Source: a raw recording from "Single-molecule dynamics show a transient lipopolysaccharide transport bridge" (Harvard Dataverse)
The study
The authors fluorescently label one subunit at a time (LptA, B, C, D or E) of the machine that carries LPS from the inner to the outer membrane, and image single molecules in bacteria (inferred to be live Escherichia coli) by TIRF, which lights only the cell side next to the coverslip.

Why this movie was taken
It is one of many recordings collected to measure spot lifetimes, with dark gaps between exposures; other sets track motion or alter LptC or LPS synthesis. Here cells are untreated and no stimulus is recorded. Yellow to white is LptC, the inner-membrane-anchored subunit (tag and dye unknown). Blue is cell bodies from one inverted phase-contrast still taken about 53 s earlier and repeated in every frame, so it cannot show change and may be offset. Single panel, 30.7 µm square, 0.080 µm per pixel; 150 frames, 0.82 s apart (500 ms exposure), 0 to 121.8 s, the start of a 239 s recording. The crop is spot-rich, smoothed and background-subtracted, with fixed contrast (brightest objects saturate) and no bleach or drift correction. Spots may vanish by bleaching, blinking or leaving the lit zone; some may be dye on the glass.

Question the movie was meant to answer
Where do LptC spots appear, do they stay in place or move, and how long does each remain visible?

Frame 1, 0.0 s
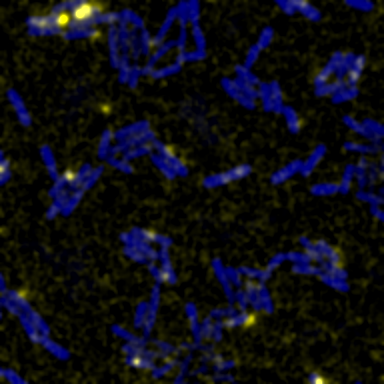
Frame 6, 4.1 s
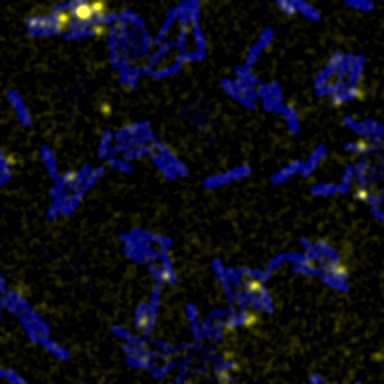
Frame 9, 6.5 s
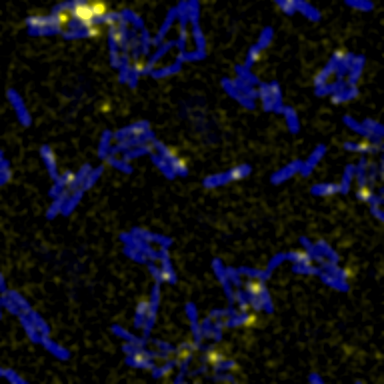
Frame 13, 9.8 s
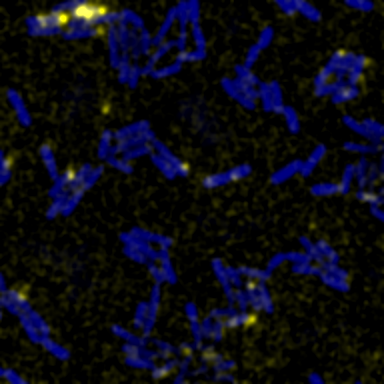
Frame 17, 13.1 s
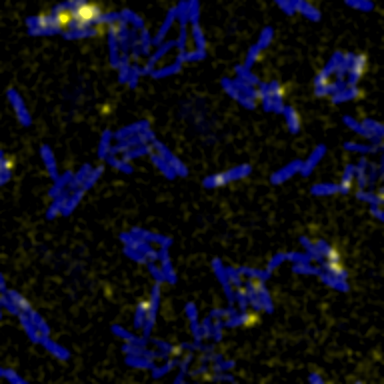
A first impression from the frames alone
LptC relights at the same meeting point of two rods after long dark gaps. Frames: LptC holds this site from 0 to 9.8 s, is dark from 10.6 s, and a spot is again at or very near it at 58.9-62.1 s and 83.4-86.6 s. By eye the last position is about 0.3 µm from the first, in the same direction as the slow shift of the long-lived off-cell spot, so after drift correction it may be nearly the same place. The notes report the first stay ending but not these returns. Inference: successive LptC molecules may use one long-lived bridge site held by LptD/E in the slow-moving outer membrane, so a site would outlive each visit. A dye with very long dark states, trapping where cells touch, or dye on the glass could give the same pattern.

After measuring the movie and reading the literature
LptC returns nearby, not to the same spot
Labelled LptC lit one bacterial cell end for ten seconds and again over a minute later, but after drift correction the two spots were 0.2 micrometres apart, and in this movie such near-returns (5 of 45 stays) are about as common as chance predicts.

What counts against the finding comes first. Its claim is that LptC returns to the same place. In the one site named, the first and last stays are 0.20 um apart after drift correction, against standard errors of about 0.01-0.02 um per axis. The reader set 0.1 um as the test. The shift is mainly along y, whereas the movie drifts along x. Tests that would decide the cause, two-colour LptC and LptD, dark times of the dye, and unlabelled cells, cannot be run here.

What is seen: a bright spot at a rod end for frames 1-13, about 48 s near background, brief signals from frame 72, and a 6-frame stay at frames 102-107. The two stays are equally bright (120 and 122). One pair of lit periods, frames 76-77 and 102-107, does agree to 0.04 um, across some weak flicker.

Is such nearness unusual? For this group the chance that a later stay falls within 2.6 px of the first is 0.04 if positions are uniform, and 0.13 if they follow brief localisations, before allowing for selection by eye. In the whole movie, 5 of 45 stays have such a near-return after more than 20 s, where 3.4 are expected (p 0.25). Planted returns are found reliably at 20% of stays and less so at 10%. Frequent reuse in this movie is therefore unlikely; rare reuse is open.

Other movies do not all agree with that. At gaps above 40 s, dense areas show an excess in LptC-013 (13 of 108 stays, 7.2 expected), LptC-001 (5 of 56, 2.1 expected) and LptB (6 of 43, 2.5 expected), but not in LptC-008 (1 of 80) or LptA (27 of 142). These p values, 0.017 to 0.033, are uncorrected. Sparse areas of 001 and 008 show stronger returns at 2.5-40 s, as blinking or stuck dye would give. The cause of either is untested.

I favour different molecules near one cell end (60%). A long dark state of one dye (15%), a reused creeping site (15%), trapping at the cell end (8%) and dye on glass (2%) remain. Smoothing and clipping could hide weak signal in the gaps but could not produce the offset.

The nearest paper I opened shows an outer-membrane protein that does not diffuse over more than about 100 nm (PMC3637615); it has no repeat visits. Blinking in live E. coli is documented for TMR. The source paper could not be read. Claims here are limited to one site, one movie's 45 stays, and five comparison movies.

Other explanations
1. Same dye after a long dark state, about 15%. For: dyes blink, one shown in live E. coli (PMC11301680); the two stays have equal peaks (120 and 122), which also fits any two single dyes; sparse areas of 001 and 008 show clear returns at 2.5-12 s (8 of 34 and 8 of 47) and 12-40 s (9 of 34 and 6 of 47), all p 0.003. Against: 48 s gap, 0.20 um offset. Dye and its dark times unknown.
2. One outer-membrane-held site reused while creeping, about 15%. For: 76-77 and 102-107 agree to 0.04 um; modest long-gap excess in dense areas of 013, 001 and LptB; at (251, 285) two stays 0.59 px apart after about 83 s. Against: none in 008, LptA, or significantly in main; the first stay moved only 0.04 px between its halves (median of 12 long stays 0.33 px, one 1.59), so a 2.56 px creep is not seen directly; (251, 285) has many brief visits. LptD/E not imaged.
3. Trapping or better lighting at a pole or cell contact, about 8%. For: rod end. Against: few brief tracks there. Not tested across poles, since outlines come from one earlier still.
4. Dye on glass, about 2%. Against: it would follow the off-cell spot, which does not move in y.
5. Drift alone: does not explain the y offset, unless the cell itself turned locally; the group's haze shows no y shift.

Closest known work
Nearest opened: PMC3637615: OmpA in the E. coli outer membrane shows no long-range diffusion (over about 100 nm). Same: slow outer-membrane anchors that could hold a site. Differs: FRAP, another protein, no repeat visits. What would be left as new is reuse of one site by successive LptC molecules, which these data do not establish.
PMC11301680 (opened): TMR switches between bright and dark in live E. coli, JFX650 does not; supports the blinking rival; another protein.
PMC7536177 (opened): PA-JF549 and other fluorophores blink over several seconds; on supported bilayers, PALM.
PMC11458178 (opened): cites the source paper; in vitro LptB2FG/LptC dynamics, no site reuse in the passages found.
PMC12738788 (opened): structures; passages found do not bear on this.
PMC13742822 (opened): abstract-length text, structural, no match.
PMC10842706 (source, not openable): same data.
PMC8727689, PMC9972910 (not opened): Lpt biochemistry and genetics.

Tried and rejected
CORRECTION to my first draft: I wrote that the excess in 001 and 008 is stronger in sparse areas. By a check that holds only in part: at 2.5-12 s and 0.1 um the ratio to chance in dense areas is as high or higher (5 against 0.3 in both). A stricter split and counting stays puts the significant 2.5-40 s excess in sparse areas, but a long-gap excess remains in dense areas of 013, 001 and LptB. I also omitted the LptB long-gap excess (4 pairs against 0.9 expected, p 0.005) and the chance at the true distance (now).
Other: two registration calls failed or were discarded (a check argument error; last block in a check, too dim). The saturated patch is unusable as a fiducial. The null in a check contains that patch and broken tracks. Density is a proxy for cells. Drift in other movies is rough and LptA was not corrected. p values are uncorrected across dozens of tests. The 1.5 px jitter in the null widens positions and so favours finding excess.
PROCESSING: each view is a 2x-enlarged, smoothed, background-subtracted crop with fixed contrast. There is no projection and frames are not averaged in the raw movie; centre fits in a check do average frames. Smoothing and clipping can hide weak signal in the dark gaps and blend two molecules in frame 12, but cannot create a one-frame on/off or a y offset. The crop was chosen to be spot-rich and the site by eye, which raises chance returns.

